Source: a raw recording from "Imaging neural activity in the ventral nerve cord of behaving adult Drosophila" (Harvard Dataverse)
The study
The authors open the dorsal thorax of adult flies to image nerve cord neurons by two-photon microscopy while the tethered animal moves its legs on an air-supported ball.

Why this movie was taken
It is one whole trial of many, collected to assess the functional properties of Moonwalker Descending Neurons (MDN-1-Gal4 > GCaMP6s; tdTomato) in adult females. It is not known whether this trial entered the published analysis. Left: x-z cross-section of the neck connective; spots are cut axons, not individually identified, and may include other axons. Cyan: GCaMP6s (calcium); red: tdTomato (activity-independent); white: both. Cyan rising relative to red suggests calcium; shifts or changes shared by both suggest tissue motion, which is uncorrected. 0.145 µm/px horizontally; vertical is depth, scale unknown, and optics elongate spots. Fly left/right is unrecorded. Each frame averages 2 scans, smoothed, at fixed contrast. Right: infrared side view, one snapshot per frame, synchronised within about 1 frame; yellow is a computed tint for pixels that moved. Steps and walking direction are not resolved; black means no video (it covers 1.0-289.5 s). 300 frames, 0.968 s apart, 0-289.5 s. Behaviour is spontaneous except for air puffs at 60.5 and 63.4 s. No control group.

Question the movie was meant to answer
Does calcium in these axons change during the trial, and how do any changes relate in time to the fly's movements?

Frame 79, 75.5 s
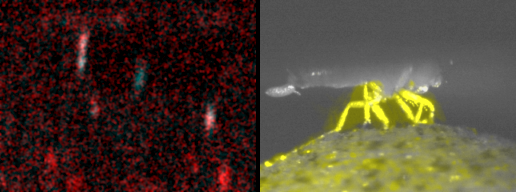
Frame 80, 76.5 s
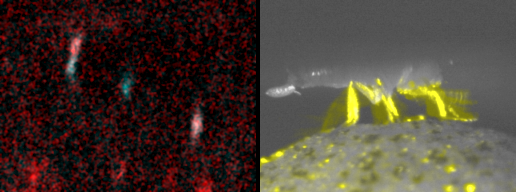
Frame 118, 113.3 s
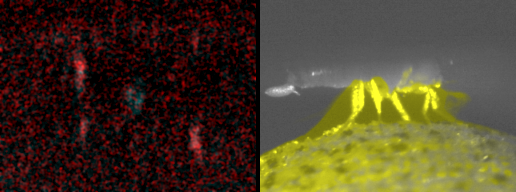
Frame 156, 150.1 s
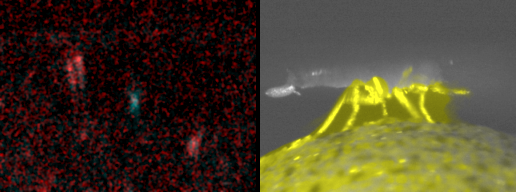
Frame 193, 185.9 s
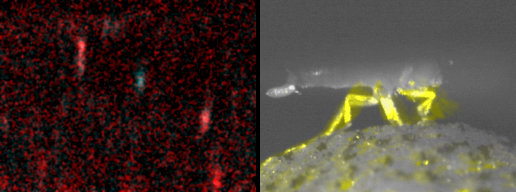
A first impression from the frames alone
Shared calcium rises seem to favour slow or uneven ball-driving over fast driving or a still ball. Seen in frames: after the puffs, many shared GCaMP6s gains fall where the legs move but the ball is slow, slowing or jerky (about 76, 90, 145-148, 164, 173, 222-224, 243-249, 263-265, 277 and 282 s). Vigorous smooth driving (107-140, 181, 190-198, 261 and 273 s) and long pauses (231, 255 s) find both axons tdTomato-rich. Inference: the axons may be recruited when stepping changes, by braking, turning, reversing or hesitating, so calcium would relate non-monotonically to ball speed. Exceptions: high calcium with a strongly moving ball at 53.3 s, steady driving at 210-220 s, and a slow ball with low calcium at 185.9 s. The pattern was picked out after viewing and needs a blind test. The notes report that driving is insufficient but do not state this intermediate regime.

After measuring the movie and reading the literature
Calcium rises rarely begin on a still ball
In four recordings from two flies, only 2 of 81 calcium rises in two bright fibres of a line labelling backward-walking command neurons began while the ball was still, but the idea that they favour slow or uneven driving was not established, because the small drop in fast driving may partly be tissue motion.

Moonwalker descending neurons are brain neurons whose activation makes a fly walk backwards. The first reader thought their calcium rose when the legs moved but the ball was slow or jerky, and was low in fast driving and in pauses. The decisive test, signed ball velocity, cannot be run on these files, and the fast-driving claim failed one artefact control.

The strongest result is about onsets. Only 2 of 81 calcium rises, in four movies of two flies, began on a still ball, where 13 were expected; in the three held-out movies it was 2 of 60. The two bright axons rise together (r 0.92-0.95), and most puffs are followed by a rise. Once the ball moves, the preference for intermediate motion is slight: 56 of 79 onsets against 60% expected (p=0.027), and p=0.058 in the held-out movies. Ball motion at onset is not below average, which counts against 'slow driving'.

The ratio is lower in the fastest third of frames than at intermediate motion here (0.40 against 0.52, p=0.004) and in two of three other movies, but not 1612. It survives an unmasked window and removal of saturated frames. It does not survive removal of axon position, jumps and tdTomato brightness, in any of four movies. Position and jump alone leave it in this movie (p=0.014) but not in the others. Because tdTomato tracks GCaMP and position tracks behaviour, this correction may remove real calcium; artefact is neither shown nor excluded. Each frame averages two scans of a moving tissue, at fixed, clipped contrast, and the tint compresses a second of motion, so processing could produce part of this difference.

Pauses are not distinctively low: still against intermediate is 0.47 against 0.52 (p=0.54), and the second fly is reversed. The named pauses are at the 45th and 41st percentile. Calcium usually decays in pauses, though in 1612 it sometimes holds or rises. Unevenness has no consistent relation to calcium. Before the puffs, fastest driving had the highest ratio. In this movie the anticorrelation with ball motion disappears after removing slow trends.

The nearest known result is the source paper's: MDN events precede brief backward walking. Later work found backward walking in tethered flies infrequent, brief and limited in speed. Retreat fits these recordings but is inferred; direction, cause and axon identity are untested. Nothing is left that I would call new. Comparing calcium at matched speed in forward slowing and backward steps, from the recorded optic flow, would settle it.

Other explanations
1. Tissue position or focus contributing to the lower ratio in fast frames, about 25% as the main cause of that part. For: the difference disappears in 4 of 4 movies with full correction; position alone reduces it to p=0.29, 0.56, 0.16 in the held-out movies; tdTomato falls with ball motion in main (r=-0.26). Against: position alone leaves main at 0.17 (p=0.011); jump alone leaves pooled held-out p=0.006; weak-axon ratio does not fall (r=+0.13, p=0.11). Position itself follows behaviour, so correction may over-subtract. It does not explain the onsets easily.
2. Slow behavioural state, about 15%. For: slow correlations -0.57, -0.18, -0.55, -0.70; after 30-s high-pass none in main (0.05, p=0.43) or 1612 (0.02, p=0.78). Against: it survives in 1638 (-0.16, p=0.036) and fly2 (-0.24, p<0.01).
3. Direction-blind recruitment by braking, turning or hesitation (the reader's idea), about 5%. For: slowing follows drive in main (r=-0.14, p<0.01); raw |change| correlates in fly2 (0.18, p=0.007); |change| is raised at onset in 1612 (p=0.01-0.04). Against: slowing is not significant in the other three; partial |change| p 0.37, 0.96, 0.08, 0.18; inverted U among moving frames only in main (p=0.004; others 0.90, 0.30, 0.33).
4. Chance or post-hoc choice, about 5% for onsets on a moving ball; likely for the 'pauses are low' and 'uneven' parts.

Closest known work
Nearest, opened: PMC6197219 (source), same neurons and method; MDN rises precede brief backward walking. Left as not found there: the lower ratio in the fastest third, which is small and not separable from tissue motion, so I claim nothing new.
PMC9605690 (passages read): backward walking infrequent, brief, limited in speed in tethered flies (Fig. 3 supplement 1); not MDN-specific; cites Sen 2017 for turning with MDN asymmetry.
PMC7710706 (passages read): MDN activation switches resting or forward walking to backward; no native activity against speed in those passages.
PMC8298091 (passages read): Pair1, synaptic partner of MDN, arrests forward walking in adults.
PMC11446846 (passages read): MDN co-activated with halt neurons.
PMC13001486 (keyword search and abstract): synchronous MDN activity needed to start backward walking.
PMC9411199, PMC12778575, PMC6097840: openings only.

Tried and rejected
Change in ball tint as jerkiness: no consistent link. Snapshot sharpness as second speed measure: poorly related to tint (r -0.15 to -0.35); only 1638 agrees (p=0.011). Inverted U among moving frames: main only. Autoregressive inverted U: main, 1638, fly2, not 1612; it includes still frames, so it partly restates decay at rest. Streak anisotropy: plotted only. Thresholds: 12 pairs computed, 5 printed. First feature script gave no output. Several tests were run without correction for number.

